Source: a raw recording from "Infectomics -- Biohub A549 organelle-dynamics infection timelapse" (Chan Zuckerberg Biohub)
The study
Live human lung adenocarcinoma A549 cells carrying a fluorescent organelle reporter were filmed in 3D on the Mantis label-free and light-sheet microscope, uninfected or infected with Zika or dengue virus, to collect organelle dynamics during infection. For this marker the record lists uninfected and dengue (MOI 5) fields.

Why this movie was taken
It is one uninfected control field (no virus or vehicle added) of many, not chosen for what it shows; fields of one well can overlap. Top panel: green = TOMM20 (mitochondria), an archive projection that may not span the whole cell depth, gamma 0.7, brightest parts can saturate. The viral sensor (magenta) shows only background in this well, so these cells appear to lack it; no channel reports infection. Bottom panel: label-free phase of the same field, one plane. 33 frames, 24.9 min apart, 5 to 18.3 h after the other wells were infected; 0.168 µm per pixel. Frames 5-6, 13-16 and 24-25 are empty in the archive and shown black. Contrast is fixed; bleaching, drift and focus are uncorrected.

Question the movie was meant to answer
Without virus, how do the mitochondria and the cells' shape, position and number behave over these hours, as a baseline for infected wells?

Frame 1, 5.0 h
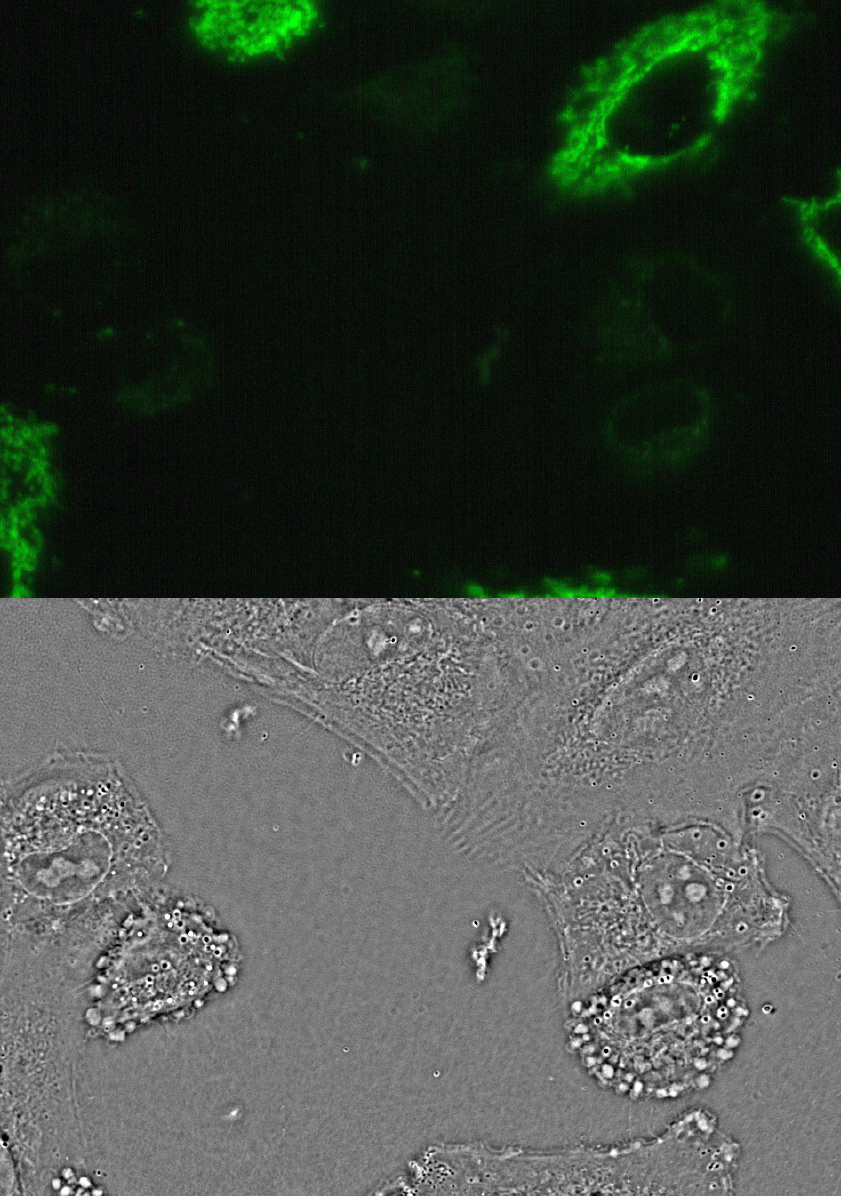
These A549 cells, a line derived from human lung adenocarcinoma, are crawling epithelial cells that normally spread on the substrate, push out actin-driven lamellae and divide about once a day. Their mitochondria make ATP and continually fuse, divide and travel along microtubules. TOMM20, an import receptor in the outer mitochondrial membrane, marks where that network lies but does not report membrane potential. Dengue can remodel mitochondria in other work, so this uninfected field asks how much network shape, migration, division and death vary without virus.

At 5.0 h the culture is sparse, with cells bordering a large open area. The brightest cell packs a dense, partly thread-like network around its nucleus, which stays dark as an organelle-free space. Several neighbours show only faint TOMM20 although phase reveals intact nuclei with nucleoli; they probably express little reporter, rather than lacking mitochondria, though focal depth could contribute. Broad, flat cells at the upper side face the gap with thin, ridged lamellae, and the lower cell has a ruffled margin. Two compact cells, in contrast, are rimmed by round, refractile bodies. These could be surface blebs or vesicles and lipid droplets, and may reflect stress or incomplete spreading; one frame cannot say whether these cells will recover or die.

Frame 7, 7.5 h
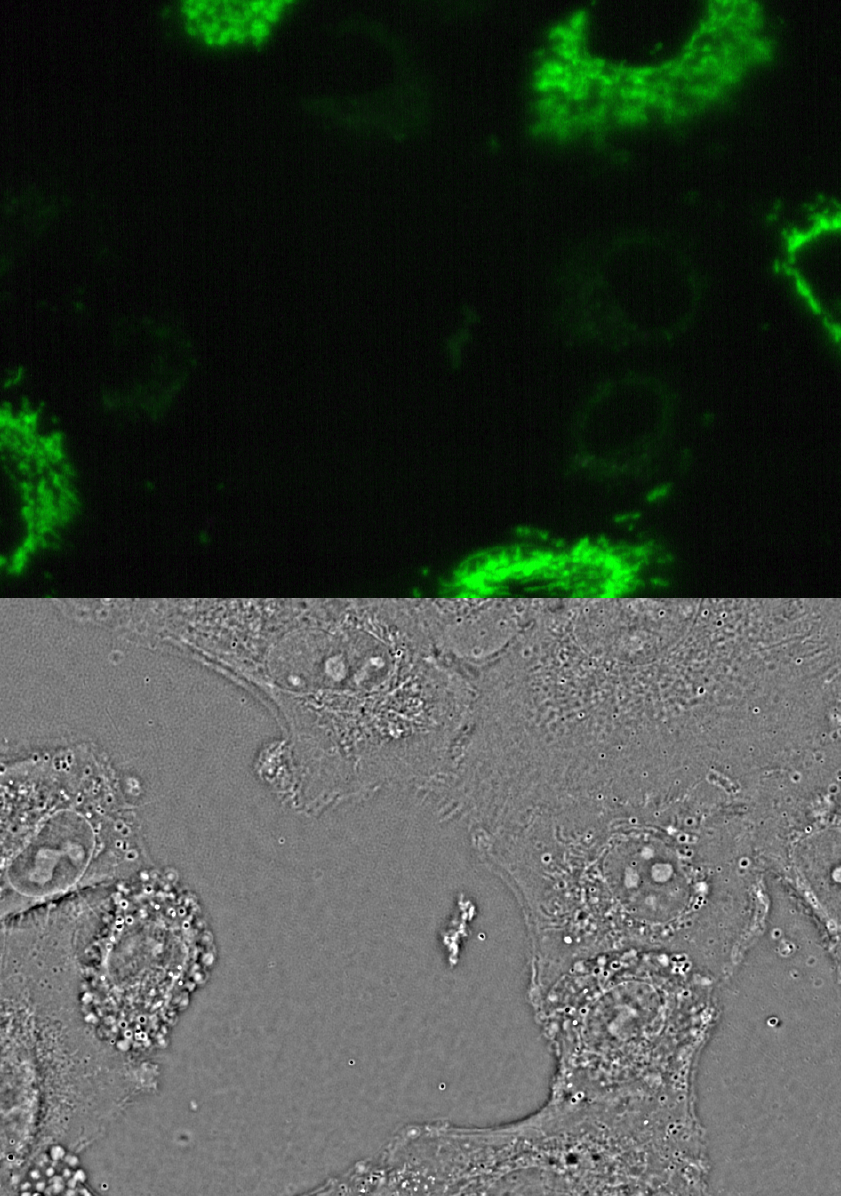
The cells are crawling and remaking contacts, with no division or death visible. The lower cell extends a corner toward the right-hand compact cell, reaches it around 6.2 h, and by 7.5 h shares a broad border with it. The smooth, concave free edge between them suggests actomyosin tension. As the lower cell enters the field, its perinuclear TOMM20 network comes into view, with a few separate short mitochondria extending toward the contact, probably carried along microtubules.

The right compact cell has flattened and lost most of its outer refractile bodies, mainly in the unrecorded stretch after 6.2 h. That favours spreading over dying, and reabsorbed surface blebs over lipid droplets, which would be less likely to vanish so fast. The left compact cell keeps its rim, even as a flat neighbour spreads beside it. The upper cell pushes a new lamella into the gap, while the bright cell moves away from it and its network broadens; its softer texture may be focus, so fragmentation cannot be inferred.

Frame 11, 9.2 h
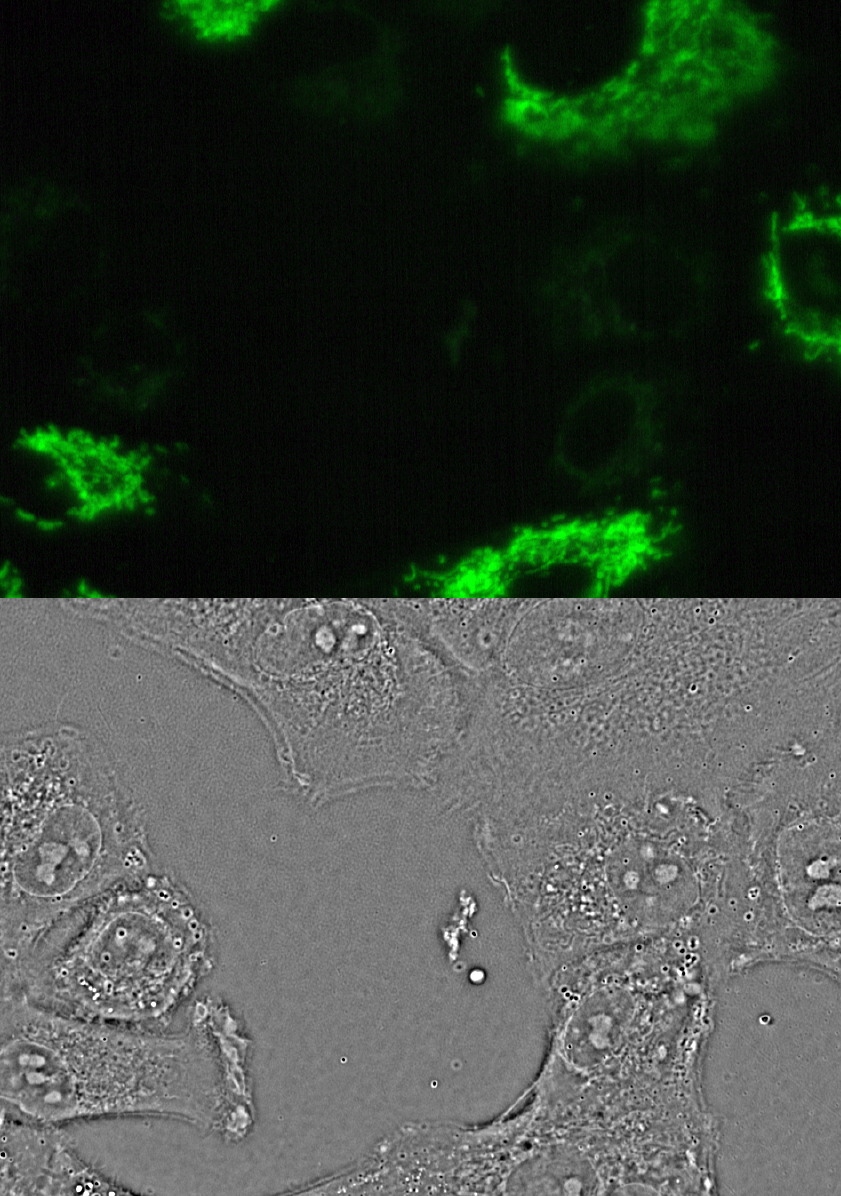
The flat, TOMM20-bright cell at the left edge appears to have gone through mitosis. By 7.9 h it has drawn in its lamella and become a smooth, round body still tethered by fine retraction fibres, as mitotic cells do when adhesions disassemble and cortical tension rises. It is still rounded at 8.3 h; by 8.7 h a smaller cell with a compact network is ruffling there, and by 9.2 h it has spread, with a nucleus, nucleoli and single mitochondria moving into its lamella. This is probably a daughter entering G1. Chromosome separation happened out of view, so the division is inferred; TOMM20 signal just below could belong to the sister.

The left compact cell, which had kept its rim, now flattens and loses most of it, as the right one did, again favouring recovery over death. The right-edge cell moves in and meets its neighbours. The brightest cell's network looks thread-like again at 7.9 to 8.3 h, then softens, so its earlier blur was probably focus.

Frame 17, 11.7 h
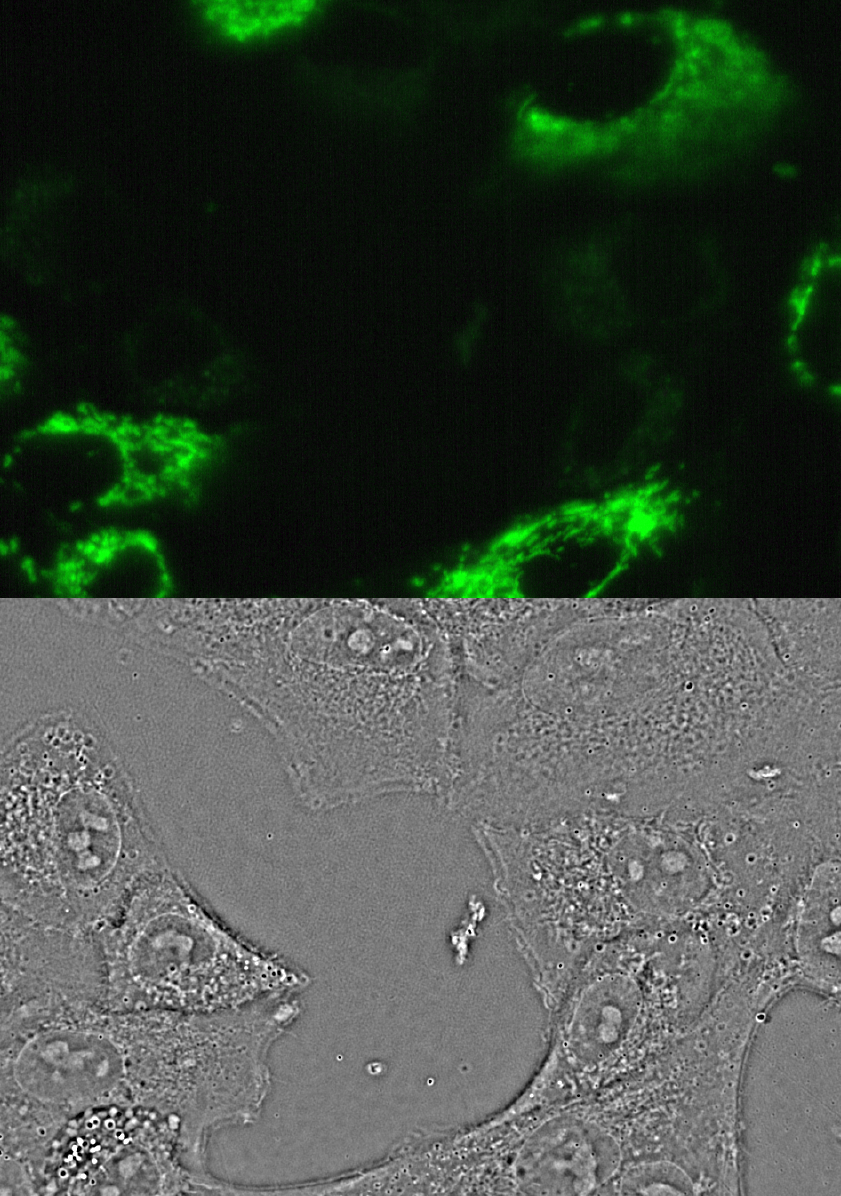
The cells are spreading and closing up around the gap rather than multiplying, with no new division or death in view. The putative daughter continues into interphase: its nucleus now looks larger and flatter, its strong edge ruffling subsides, and its mitochondria open from a compact mass into a network curving around the nucleus. The cell below it moves into view with its own TOMM20 ring and a cluster of refractile bodies beside the nucleus, perhaps lipid droplets or vacuoles. A bleb-rimmed cell already stood in that corner beside the rounded mother at 7.9 to 8.3 h, so this is more likely that older neighbour than the sister, though it was out of view in between.

The left compact cell has lost most of its remaining rim and extends a pointed protrusion into the gap, supporting recovery. The lower cell stretches along the gap toward the left group, leaving a smooth concave edge that suggests a contractile actomyosin cable. Its mitochondria now form roughly parallel threads converging on a dense patch, probably following microtubules as the cell elongates. The brightest cell's network stays soft, which focus could explain.

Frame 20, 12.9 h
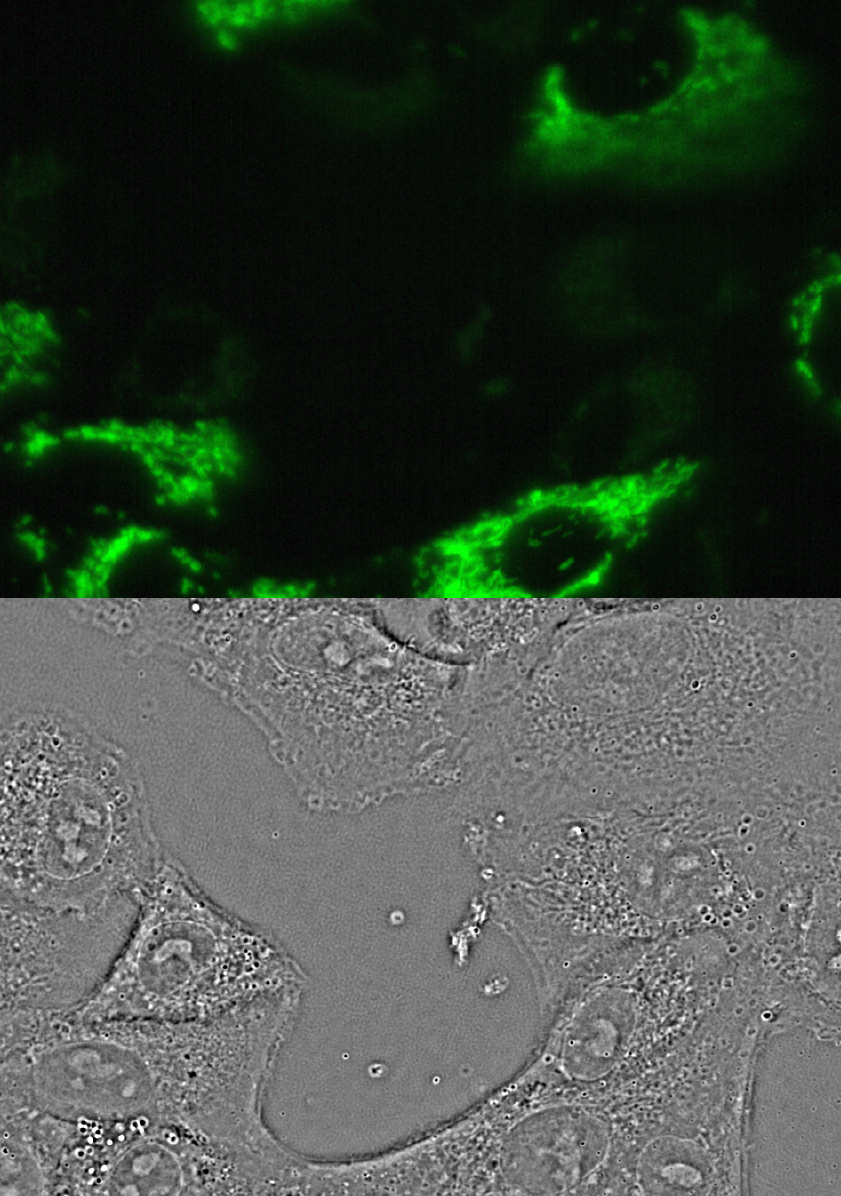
The cells keep closing the gap by spreading and pulling on shared edges. The lower cell and the left group have filled the corner between them, and their ruffled border becomes a smooth U-shaped edge by 12.5 h, suggesting actomyosin tension across their contact. The left compact cell stays triangular but tightens, its rear edge becoming a strong concave arc as a TOMM20-bright neighbour moves in from the left.

In the lower cell, the dense mitochondrial patch opens into separate threads by 12.1 h, which then fill a tapering process, probably along microtubules. Short mitochondria seen across the nucleus by 12.9 h must lie above or below it. The brightest cell's threads sharpen at 12.1 to 12.5 h and soften again, supporting focus rather than fragmentation.

Between the upper cells, a thick cell with fibre-like attachments appears at 12.5 h and changes shape by 12.9 h. It could be mitotic rounding or retraction; division cannot be claimed. The lower-left cell's refractile cluster thins as the cell comes into view, without signs of death.

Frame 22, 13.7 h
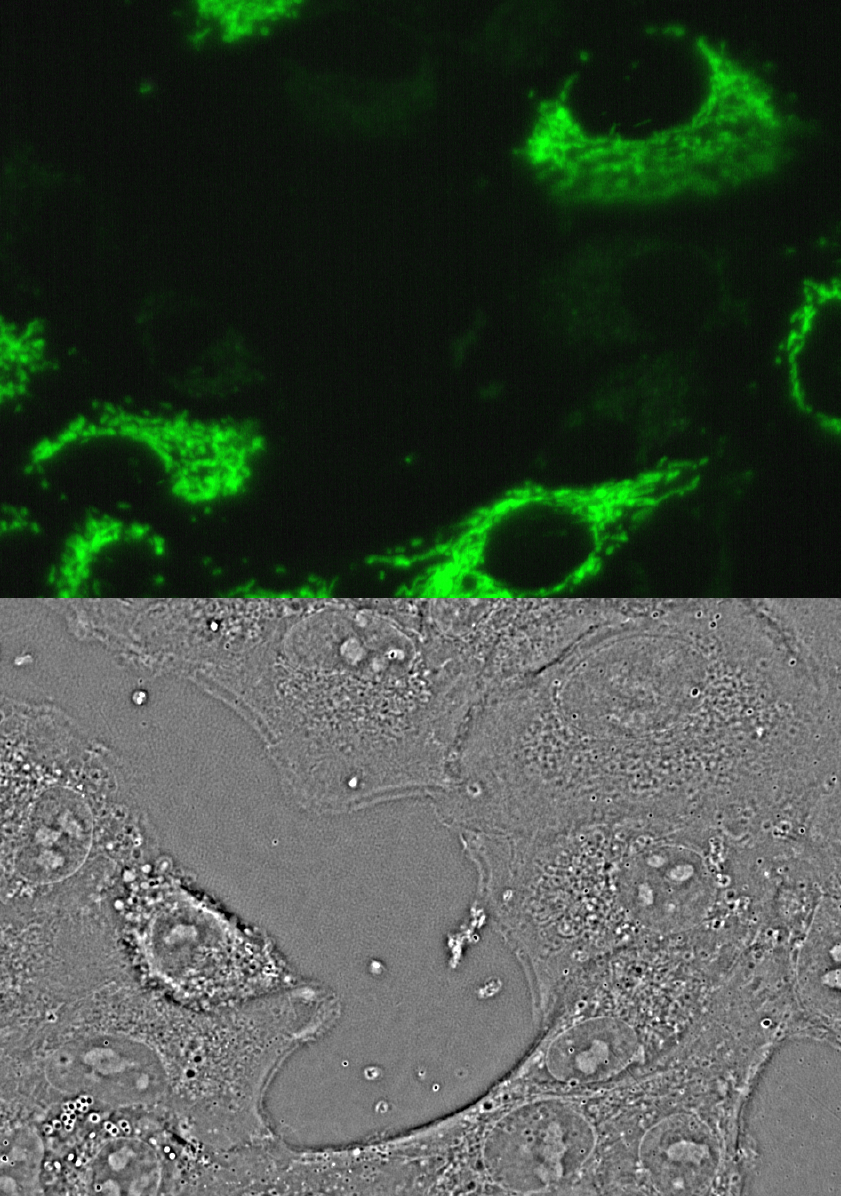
The left compact cell contracts again while its neighbours keep spreading. It is still triangular at 13.3 h, but by 13.7 h it has pulled in its rear corners and become a thick oval rimmed with refractile bodies. This qualifies the earlier reading of recovery: its spreading was reversible. Renewed cortical contraction with loss of adhesion, perhaps with surface blebbing, is likely; its nucleus and nucleoli remain visible, so death cannot be called. The flat cell beneath it pushes a ruffled lobe into the gap, narrowing the mouth of the U-shaped bay.

The thick cell between the upper cells flattens by 13.3 h, showing a nucleus and faint TOMM20, and the opening beside it closes to a thin seam by 13.7 h. Rounding at 12.5 h and respreading within 50 min fits either a division mostly out of view or an interphase retraction; both leave retraction fibres in other cells (PMC10165398), so the movie does not decide.

In the lower cell, the short mitochondria across the nucleus are gone from view by 13.7 h, through movement or focus, while threads extend along both processes. The brightest cell's network sharpens again, so its intervening blur was not lasting fragmentation.

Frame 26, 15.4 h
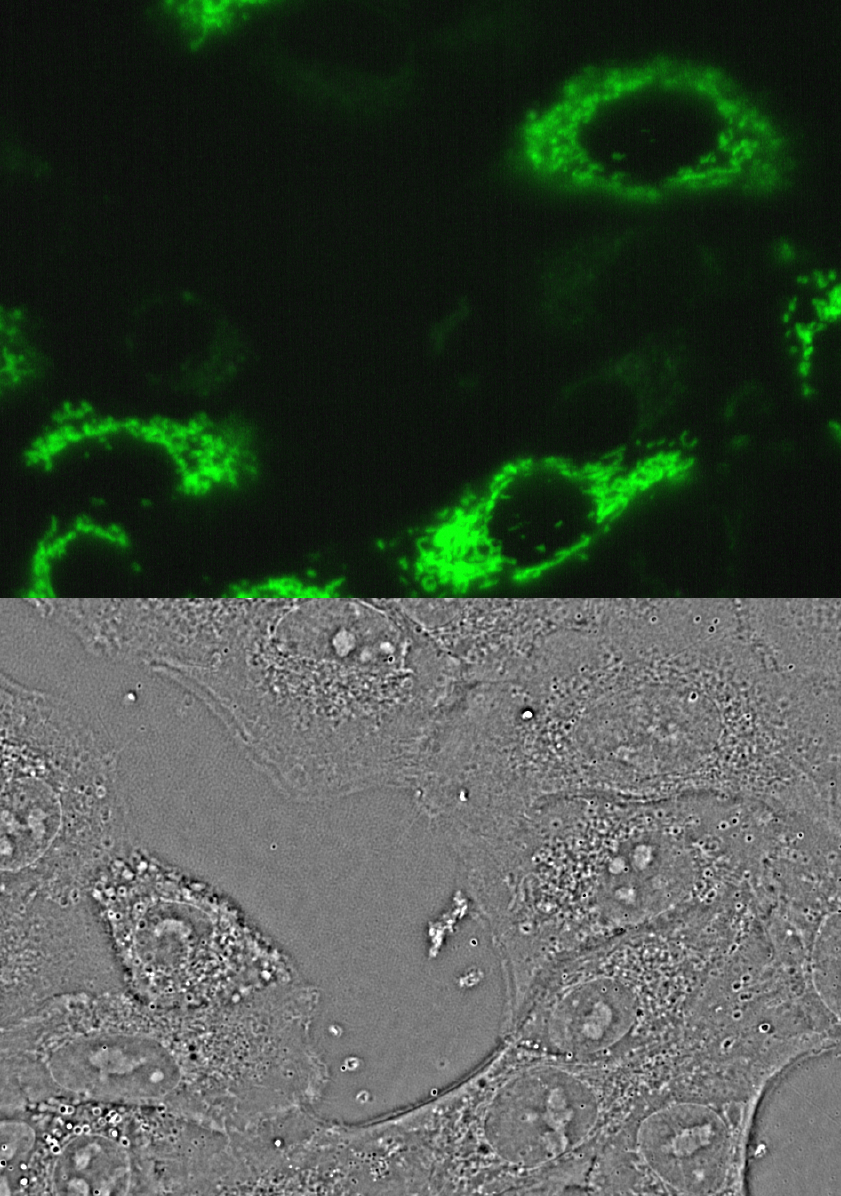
The cells keep filling the gap, with no division or death visible. The flat cell beneath the left compact cell advances its whole margin and fills the side of the U-shaped bay, so its ruffled lobe merges into a broad, thin front. The right compact cell's nucleus also shifts several micrometres gapward. The left compact cell stays pointed at 14.1 h but is broader by 15.4 h. It keeps its refractile rim and nucleoli, which fits cycles of contraction and partial respreading better than dying.

The brightest cell recentres its nucleus, which moves steadily into the former mitochondrial crescent while the network opens into a ring around it. Forces from actomyosin or microtubule motors probably drive this.

The lower cell's long threads at 14.1 h look shorter and more clumped by 15.4 h, with small mitochondria again across the nucleus; the right-edge cell's arc also looks more broken. These mitochondria are sharp, so blur alone is not enough, but fission and a changed focal plane both remain possible. Such variation belongs in the uninfected baseline.

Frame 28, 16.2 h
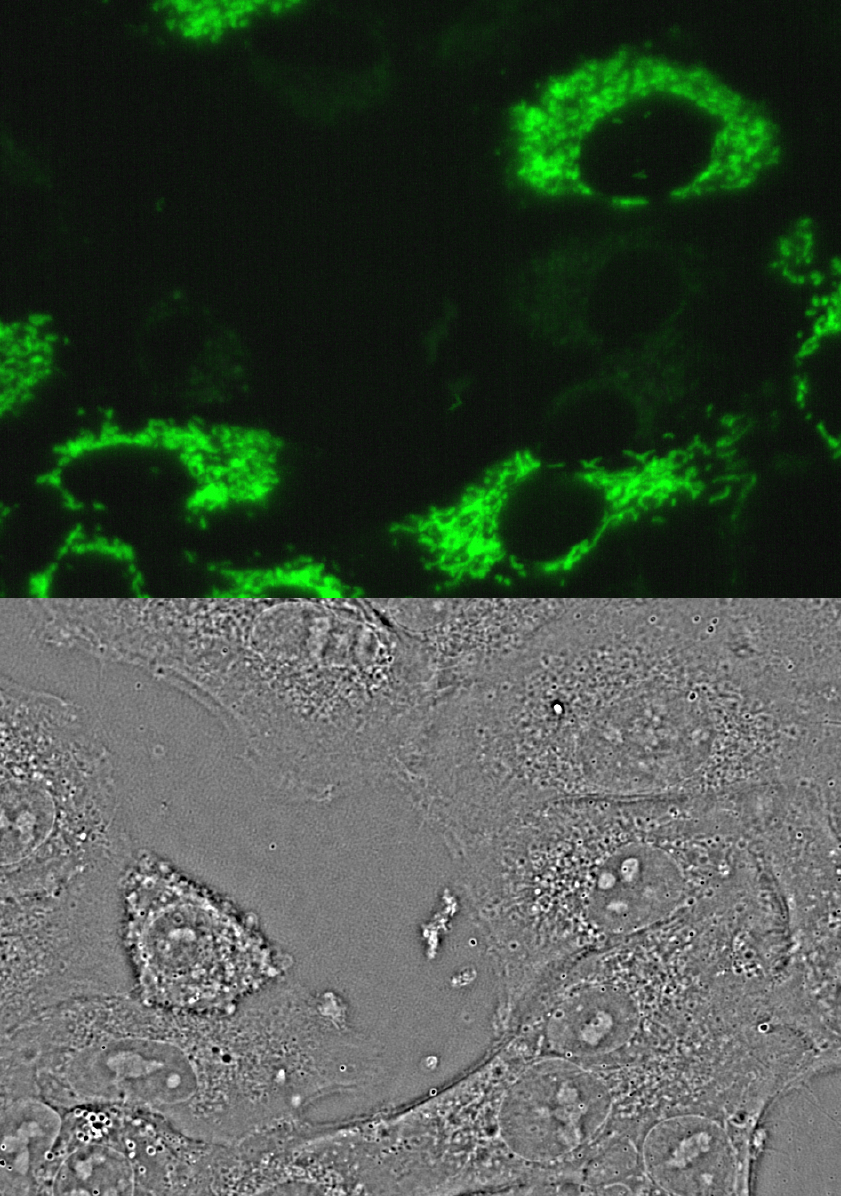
The cells continue to close the gap by whole-cell migration, with no division or death visible. The flat cell beneath the left compact cell carries its nucleus and TOMM20 arc about 3 µm gapward in 50 min, behind a thinner, less ruffled front, so its body is following its lamella. A TOMM20-bright cell also moves in from below, between this cell and the lower cell, its mitochondria capping a nucleus that is just entering view; this adds to the cells in view by arrival. The left compact cell pulls in its rear and keeps its rim and nucleus, another contraction without collapse. A ridge appears where the right-edge cell meets its neighbours, probably from overlapping or compressed margins.

The lower cell's mitochondria fan out again as separate threads along its right process, so the clumping at 15.4 h was not lasting fragmentation. The brightest cell's nucleus settles against one side of its ring, thinning the mitochondria there; the recentring was only a passing position.

By 16.2 h the upper cell's nucleus has lost its distinct round nucleoli behind several parallel bands. Folding under lateral compression is my guess; early chromosome condensation or a focal shift remains possible.

